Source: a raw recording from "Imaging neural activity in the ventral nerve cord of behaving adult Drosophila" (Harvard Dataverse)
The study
The authors open the dorsal thorax of adult flies to image nerve cord neurons by two-photon microscopy while the tethered fly moves its legs on a spherical treadmill.

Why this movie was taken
It is one whole trial of many, collected to learn when Moonwalker Ascending Neurons (MANs), which project from nerve cord to brain, are active during spontaneous behaviour. Left: x-z cross-section of the neck connective, cutting axons; the line labels a dorsal and a ventral pair, but spots are not individually identified and may include other axons. Cyan is GCaMP6s (calcium), red is tdTomato (activity-independent), white is both. Cyan rising relative to red reports calcium; shifts or changes shared by both suggest tissue motion, which is uncorrected. 0.104 µm/px horizontally; depth scale unknown, spots elongated by the optics; fly's left/right unrecorded. Each frame averages 2 scans, smoothed, with fixed contrast. Right: simultaneous infrared side view; computed yellow tint marks pixels that moved during that frame. One snapshot per frame, so steps and walking direction are not resolved. 300 frames, 0.727 s apart, 0-217.3 s. No air puff detected; no control group.

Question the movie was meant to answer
Does calcium in the labelled axons change during the trial, and how does any change relate to the fly's movements?

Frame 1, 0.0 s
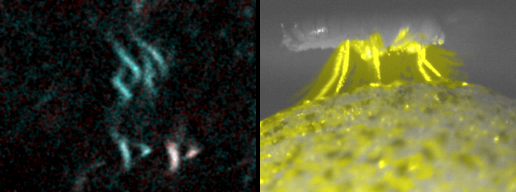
Ascending neurons carry information about the body from the ventral nerve cord, which houses the leg motor circuits, through the neck connective to the brain. Moonwalker Ascending Neurons belong to this class, and activation experiments elsewhere link them to backward walking by promoting persistent stepping. What they report during spontaneous behaviour is the question here. When an axon fires, calcium enters through voltage-gated channels and GCaMP6s brightens within a fraction of a second, then fades over a second or more. tdTomato ignores calcium, so it acts as a reference for movement of the connective.

At the start the fly is active: its legs are blurred into a fan of motion, and the ball beneath them has moved, though one snapshot cannot separate walking from other leg movements. The cut axons form an upper cluster, probably dorsal, and a lower group. GCaMP6s dominates the upper profiles and the lower pair on one side, whereas the lower pair on the other side carries comparable or stronger tdTomato. That difference could reflect calcium, but unequal expression of the two proteins explains it equally well without a baseline. The slanted, kinked profiles probably combine optical elongation with tissue displacement during scanning. Only changes from this state can reveal activity.

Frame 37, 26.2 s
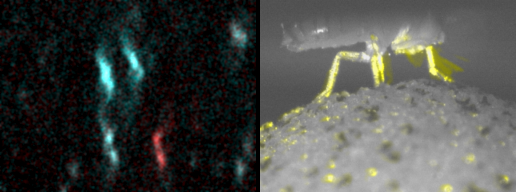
The dorsal axons' calcium falls during steady locomotion and then surges as that locomotion breaks up, beginning before the fly stops. From 4.4 to 21.8 s, while the legs and ball move vigorously, tdTomato dominates both upper profiles, so GCaMP6s is low. After movement first falters at 22.5 s, GCaMP6s nears balance by 23.3–24.0 s and dominates by 25.4 s, with the ball still moving. At 26.2 s, when the ball is nearly still and most legs are planted, calcium is already at its plateau. Connective displacement would shift both fluorophores, and fixed expression cannot reverse this ratio, so a burst of spiking probably raised calcium. Since it precedes the near-still moment, it could mark the end of a bout, a push against the ball or a posture change; one event cannot decide.

The ventral profiles diverge: one becomes richer in GCaMP6s while the other, near balance until about 18 s, becomes tdTomato-dominated, so its calcium falls.

Two corrections: the dorsal GCaMP6s at 0.0 s now looks like raised calcium, and the doubled profiles were probably single axons caught in two positions by averaged scans.

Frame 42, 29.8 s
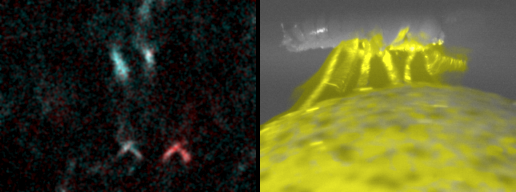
The dorsal axons' calcium stays high through a stop-start bout and then begins to fall as vigorous movement resumes. GCaMP6s still dominates both upper profiles at 26.9 s, when the legs and ball move, and at 27.6 s, when the fly is almost still, so their calcium does not simply mirror stillness. By 29.8 s, with legs and ball in strong motion, both profiles are paler and one is nearly balanced with tdTomato. This gradual loss fits calcium clearance and GCaMP6s's slow decay after spiking slows; active inhibition is not required. Spiking may have ended earlier than the signal suggests.

The ventral pair doubles or bends together during movement, as expected if the connective shifts. One ventral axon drifts from GCaMP6s-rich toward balance, perhaps a weaker calcium decline, while its partner stays tdTomato-dominated. Unequal expression may contribute to that asymmetry, but it cannot explain why the partner was near balance during the steady movement of the first 18 s and is tdTomato-dominated now; its calcium has probably fallen since that long bout broke up.

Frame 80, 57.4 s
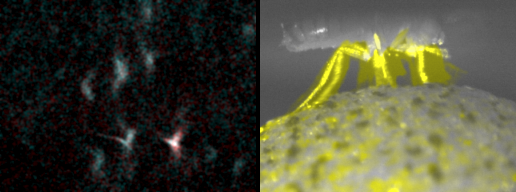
The dorsal axons repeat their calcium cycle, and again the surge begins during faltering movement rather than after the stop. From 34.2 to 43.6 s, as the legs and ball move vigorously, tdTomato alone outlines the upper profiles, so the axons are still in view but low in calcium. The first slowing, at 44.3–45.1 s, brings no rise. GCaMP6s climbs at 46.5 s and dominates by 47.3 s, while the ball moves and the legs are drawn in beneath the body; by 48.0 s, when the fly stands, the rise is complete. In other flies, MANs are most active when the fly pushes the ball or walks backward and less so in forward walking [PMC10076225]; a brief push would fit here but cannot be resolved. Calcium remains high at 53.1 s in renewed movement, then fades toward balance by 57.4 s.

The tdTomato-rich ventral axon tends the opposite way: GCaMP6s rises toward balance during movement, recedes at 48.0 s and returns by 57.4 s. This fits movement-related activity. The extra profiles at 53.1 s are probably displaced copies; the middle ventral one may overlap both axons.

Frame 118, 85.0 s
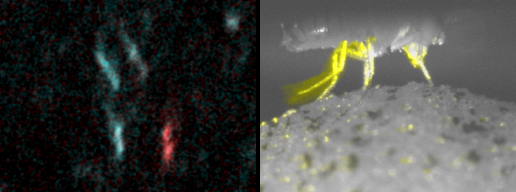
The dorsal axons' calcium rises during ball movement and drains away in pauses, so stopping itself does not drive them. GCaMP6s recovers from 58.2 s and is high by 61.1 s, with the fly still moving. When the ball stops at 61.8 s and the forelegs sweep, calcium is already at its peak; it then falls by about a third of its GCaMP6s share by 66.2 s while the sweep continues, as expected of clearance after spiking slows. It rises again at 69.8–71.2 s within unbroken vigorous movement, falls by 75.6 s although that movement continues, and is low at 80.7 s as the fly stands. The next rise starts at 82.2 s in a brief spell of ball movement and peaks near 84.3 s; by 85.0 s, as the hind legs sweep over a nearly still ball, it has crested. A particular effort or posture within movement is a better candidate than stopping or foreleg sweeping.

Both ventral axons are tdTomato-dominated at 66.9 s, but that is the first moment after a five-second pause; the tdTomato-rich one gains GCaMP6s over the next three to five seconds of movement and loses it again in the pause near 80 s, which supports the movement-related reading. At 85.0 s one is GCaMP6s-rich while its partner is not, a divergence that shared displacement would not readily produce.

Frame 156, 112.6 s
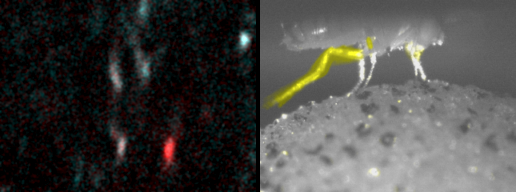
The dorsal axons stay quiet through foreleg sweeps and rise when a short bout of movement passes into hind-leg sweeping. Calcium is low at 89.4 s as movement begins, recovers only to balance by 90.9 s, then falls from 94.5 to 98.8 s although the forelegs sweep repeatedly over a nearly still ball. It is also low during quiet standing at 103.2 s. At 105.4 s it jumps to balance while legs and ball move, and by 108.3 s, with the hind legs sweeping, GCaMP6s dominates both dorsal profiles. It is fading by 112.6 s while those legs stay outstretched, so spiking has probably slowed. As at 82–85 s, the rise begins in the movement that precedes the hind-leg sweep, so a push, a posture change or the hind-leg action itself could drive it; foreleg sweeping gave no rise here or at 61.8–66.2 s.

The GCaMP6s-richer ventral axon falls to tdTomato dominance by 98.8–103.2 s and partly recovers, yet is balanced at 94.5 s while the dorsal pair is low, so its activity is probably partly independent. Its partner stays tdTomato-dominated but gains a little GCaMP6s in the 90–93 s bout. Doubling of both at 98.8 s is probably displacement.

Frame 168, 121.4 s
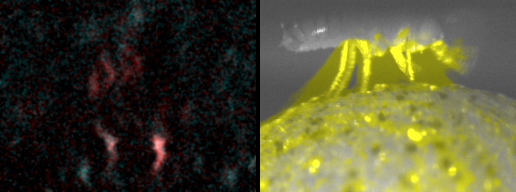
The dorsal axons go quiet while the same raised legs keep sweeping, so moving those particular legs is not enough to sustain their firing. GCaMP6s weakens by 114.1 s, and tdTomato dominates both profiles from 115.6 to 118.5 s over a still ball. The loss over about three seconds fits GCaMP6s decay after spiking has slowed. A dependence on hind-leg movement alone is therefore weaker. A brief push, posture change or bout onset is a better candidate, though none is isolated here. Calcium remains low as the legs settle at 119.9 s and vigorous movement begins at 120.7–121.4 s, so a bout's first moments do not always raise it.

The tdTomato-rich ventral axon instead gains GCaMP6s at 121.4 s as legs and ball move strongly, supporting the movement-related reading, though one frame is thin support here. Its partner is near balance, slightly GCaMP6s-rich, at 115.6 s, and is on the tdTomato side from 119.9 to 121.4 s, again independently of the dorsal pair. Paired doubling at 114.1 and 117.0 s is probably displacement.

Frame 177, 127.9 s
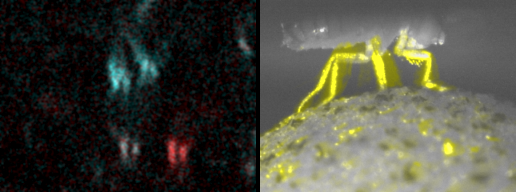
The dorsal axons' calcium surges again as vigorous movement breaks off, strengthening the link to a change in behavioural state. tdTomato dominates both profiles through 123.5 s while the legs and ball move strongly. By 125.0 s the ball is nearly still and GCaMP6s dominates both, so a spiking burst probably began within about 1.5 s. Legs at one end still sweep, but they were already moving while calcium was low, so the sweep alone is a poor trigger. Low calcium in earlier standing also fits a signal tied to the transition rather than to stillness, although posture remains possible. It stays high through renewed movement at 126.5 and 127.9 s, through slow decay, continued firing or both.

The tdTomato-rich ventral axon changes the opposite way: GCaMP6s peaks near 122.1 s and is largely lost by 125.7 s, so the movement-related reading no longer rests on one frame. Yet it stays low when movement resumes, so brief movement may not suffice. Its partner stays near balance; doubling of both at 123.5 s fits displacement.

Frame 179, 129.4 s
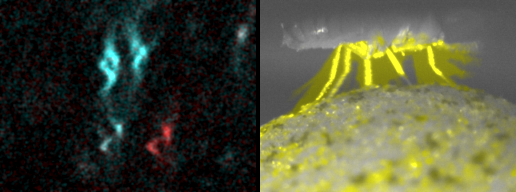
The dorsal axons probably keep firing, or fire again, as movement becomes vigorous. Their GCaMP6s share holds level from 125.8 to 127.9 s, despite smeared, paler profiles, and then climbs further at 128.6 and 129.4 s while the legs sweep widely and the ball moves. Slow decay from the 125.0 s burst, which I left open, cannot explain a level and then rising ratio. A signal that only marks stopping is also less likely; a change of bout, a strong push or a posture adjustment fits better, though none is isolated.

At 128.6 s all four axons appear twice with a similar offset, so the connective probably jumped between scans, perhaps because the body strained. Displacement alone would not favour GCaMP6s.

The ventral axons diverge again. The one near balance becomes richer in GCaMP6s, probably a calcium rise, although haze from the bright dorsal axons may contribute. Its partner stays tdTomato-dominated, but renewed movement has lasted only about a second; near 121 s the same axon also needed more than a second of movement to rise, so this is not evidence against the movement link.

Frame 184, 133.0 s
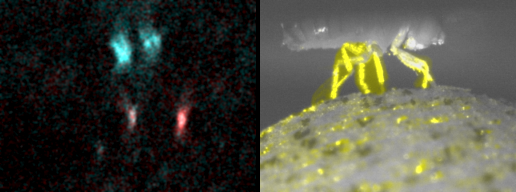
The dorsal axons hold high calcium across alternating movement and pauses, so their signal now looks more like a sustained state, or repeated bursts, than a single response to stopping. GCaMP6s dominates both during strong leg and ball movement at 130.1 and 130.8 s, during the near-still pause with a raised-leg sweep at 131.5 s, and when movement resumes. The profiles are paler at 132.3 s, when they are also badly smeared, but GCaMP6s is strong again at 133.0 s as the ball slows and the legs are drawn in beneath the body. About eight seconds after the rise at 125.0 s, one burst with slow decay is unlikely. Repeated starts and stops, or a lasting change in posture or effort, could be driving the firing.

The GCaMP6s-richer ventral axon falls to balance, then slightly toward tdTomato, while the dorsal pair stays bright. Its calcium probably declines independently, and this weakens the dorsal-haze explanation offered at 129.4 s. Its partner remains tdTomato-dominated, paling briefly at 130.8 s and again at 133.0 s. Movement here comes in spells of only one to three seconds, so a signal that builds slowly with movement would be expected to stay low.

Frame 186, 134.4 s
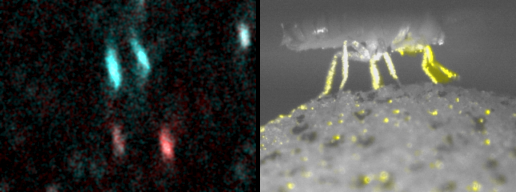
The dorsal axons stay high in calcium from vigorous movement into another pause, which supports the sustained state or repeated bursts suggested at 133.0 s. GCaMP6s dominates both at 133.7 s, when legs and ball are moving, and at 134.4 s, when the ball is nearly still and most legs are planted while those at one end sweep. Calcium was already high before this stop, so the stop did not start it, although fresh spikes could be maintaining it. The sharper, seemingly brighter profiles at 134.4 s need no new burst: smeared positions have probably merged as the tissue steadied.

The ventral axons do not join in. The less tdTomato-rich one is lower in GCaMP6s than at 133.0 s, suggesting its calcium has fallen further, while its partner remains tdTomato-dominated.

All four axons lay displaced toward the dorsal side during the preceding movement and now settle back to about their usual depth, as expected when the body relaxes its strain in a pause. The profile carrying both fluorophores far lateral to the dorsal pair has been in view in many earlier frames whenever the tissue lies in this position. It could be another labelled axon or autofluorescent tissue, and its appearance is not evidence of activity.

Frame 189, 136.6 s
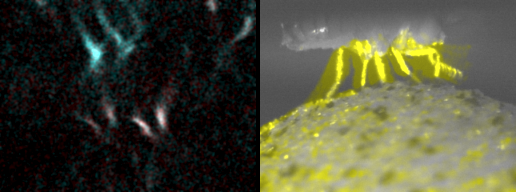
The tdTomato-rich ventral axon probably gains calcium as the fly breaks from a pause into vigorous movement, while the dorsal pair stays active. At 135.2 s the ball is still, most legs are planted and this axon is strongly tdTomato-dominated. As legs and ball move at 135.9 s, one of its two displaced copies is already closer to balance, and by 136.6 s both are nearly balanced. Displacement can duplicate an axon but should not raise its GCaMP6s share. A similar rise followed the start of movement at 120.7 s, which strengthens the movement link; its silence in the short, broken bouts near 130 s suggests that duration or kind of effort matters. Its partner gains GCaMP6s too, somewhat less.

GCaMP6s dominates the dorsal axons through both pause and movement, again fitting sustained or repeated firing. They are paler once smeared, but their share against tdTomato falls only slightly. The three upper profiles at 135.9 s are probably two axons with overlapping copies, and by 136.6 s all four axons are carried toward the dorsal side as the body works.

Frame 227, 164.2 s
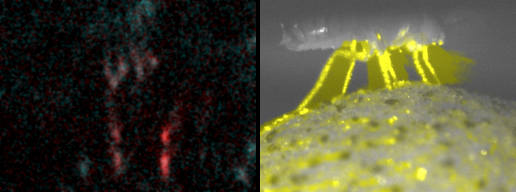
The dorsal axons' prolonged active period breaks up and gives way to low calcium. GCaMP6s still dominates them at 141.0 s, declines as movement turns stop-start and reaches tdTomato dominance by 146.9 s, then rebounds within about two seconds as strong movement returns and is high at 149.0–150.4 s. That return suggests repeated bursts rather than one continuous state. It then drains away: by 154.8 s the ball is nearly still while the forelegs sweep and calcium has fallen, so this pause and these sweeps bring no visible response. When vigorous movement resumes at 163.5–164.2 s, GCaMP6s begins to recover from its lowest level.

The ventral axons join in at 141.0 s, after several seconds of nearly continuous movement: one becomes strongly GCaMP6s-rich, its partner nears balance, and their matching kinks point to shared displacement. Both lose GCaMP6s over the following pauses, as a movement-related signal would.

During quiet standing at 159.9 s tdTomato dominates all four in similar proportion, probably close to their resting state. Calcium differences, more than unequal expression, therefore explain most of the ventral asymmetry seen earlier.

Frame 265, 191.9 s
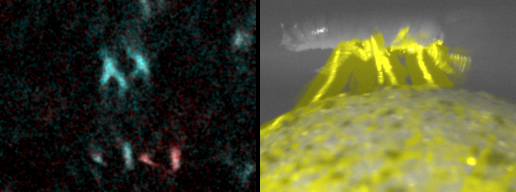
The dorsal axons rise twice, each time starting while the legs and ball move. The rise under way at 164 s peaks near 166.5–167.2 s as a short bout passes into hind-leg movement over a nearly still ball; it is moderate at 168.6 s and gone by 173.0 s, although those legs kept moving until about 171 s. tdTomato then dominates all four axons during quiet standing at 173.7 s, foreleg sweeping at 178.1 s and the start of vigorous movement at 182.4 s. Foreleg sweeps, hind-leg sweeps and a bout's first moments are therefore not sufficient to drive them.

By 183.9 s GCaMP6s has recovered to balance in full movement, and it dominates at 186.1 s with the legs drawn in beneath the body, just before the ball slows at 186.8 s. The burst thus precedes the slowing. It stays high in vigorous movement at 191.9 s, which probably requires continued or repeated firing, as around 130 s.

The ventral axons join more gradually. From tdTomato dominance at 182.4 s, after several seconds of standing, both gain GCaMP6s as movement continues; by 190.5 s one is GCaMP6s-rich and its partner paler. Their paired copies indicate displacement, but the altered ratio suggests calcium, and the slow build during movement supports the movement link.

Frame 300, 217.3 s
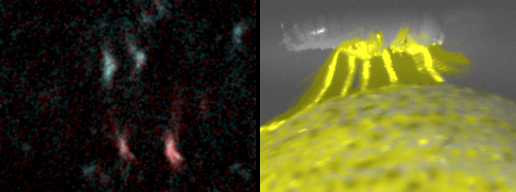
All four axons share a high-calcium episode but enter and leave it separately, so they do not follow one common input. GCaMP6s dominates the dorsal pair at 196.2 and 200.6 s, both in vigorous movement. The tdTomato-rich ventral axon joins late, reaching balance or a slight GCaMP6s excess by about 198–200 s, after some fifteen seconds of nearly continuous movement. The connective has shifted markedly by then, but displacement alone should not change that ratio.

The dorsal calcium then falls to tdTomato dominance by 208.6 s, despite strong leg and ball movement. That ventral axon stays at balance until about 212 s and fades over the following pause, as its partner does. The dorsal axons meanwhile rise again at 213.7 s, as a short bout ends, and remain moderately raised at 217.3 s, when both ventral axons are tdTomato-dominated.

Calcium therefore does change during this trial, and in two ways. The ventral axons, especially the tdTomato-rich one, follow how much the fly has moved over the last few seconds. Dorsal bursts mostly begin inside short or faltering bouts of movement and subside in sustained movement or rest, with a long high spell near 190–203 s as an exception; pushing, posture or effort may set them, but this trial cannot establish that.

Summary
Ascending neurons carry information about the body from the leg motor circuits of the nerve cord to the brain. When their axons spike, calcium enters and GCaMP6s brightens against tdTomato, then fades over seconds. The dorsal pair rose and fell together throughout (correlation 0.96). Their calcium was high at 0 s, low during sustained vigorous movement (about 7–22 and 34–44 s), and high again near 26, 48–62, 71, 85 and 109 s. From 125.0 to about 142 s it stayed high or was repeatedly renewed through movement and pauses, longer than one decaying burst would explain. It rose again near 150 and 167 s, stayed high from 186 to 204 s, fell by 208.6 s and partly recovered at 213.7 s.

The ventral axons followed a different course. The tdTomato-rich one gained GCaMP6s over seconds of movement and lost it in pauses; its partner did so more loosely, with rises of its own (85.0 s). During quiet standing at 159.9 and 173.7 s, tdTomato dominated all four, probably close to rest.

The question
The movie answers in part. Calcium clearly changes: the GCaMP6s share rises and falls in axons that tdTomato keeps in view, which displacement alone should not produce (compare 123.5 with 125.0 s). In the ventral axons it follows movement: the tdTomato-rich axon's share tracks ball movement averaged over the preceding few seconds (correlation 0.85; its partner 0.71), far beyond chance alignment. The dorsal pair shows no such relation (0.13). Its rises mostly begin while the ball moves, often in short or faltering bouts (23.3, 46.5, 82.2, 105.4, 164.2, 184 s), and pauses and foreleg sweeps are followed by decay (61.8–66.2, 94–99 s), so stopping itself is not the trigger. Vigorous movement alone is not enough either (10–22, 34–44 s), though calcium stays high in some (191.9 s). In other flies MANs are most active during pushing on the ball and backward walking, more weakly in forward walking [PMC10076225]; brief pushes would fit the dorsal pattern. The sampling cannot resolve walking direction, steps, pushes or precise order, and the axons are not individually identified as MANs.

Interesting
First, dorsal and ventral axons separate: one pair ignores how much the fly moves while the other follows it. They may be different cell types or receive different inputs. I am fairly sure of this for this trial. In an earlier trial of the same fly and in one other fly both pairs followed movement moderately, and a third fly hardly stood still and showed no relation, so it may not be general. Label single neurons and compare them across trials with long rests and long walks.

Second, dorsal calcium persists across alternating movement and pauses (125.0–142 s) yet drops in steady movement. Broken, stop-start movement goes with higher dorsal calcium across the trial (correlation about 0.5). A lasting state of effort or posture, or repeated pushes, could drive it; the cause is a guess. Faster imaging with tracked legs and ball rotation, or voltage recording, would separate these.

Third, the axons are displaced more when dorsal calcium is high (128.6, 136.6, 200 s; correlation about 0.35 across the trial), although displacement is unrelated to ball movement. Body strain could both move the connective and activate the axons. The link is modest, and doubled profiles make displacement hard to measure. Correlate tdTomato displacement with motion-corrected calcium across trials, and measure leg force or abdominal posture.

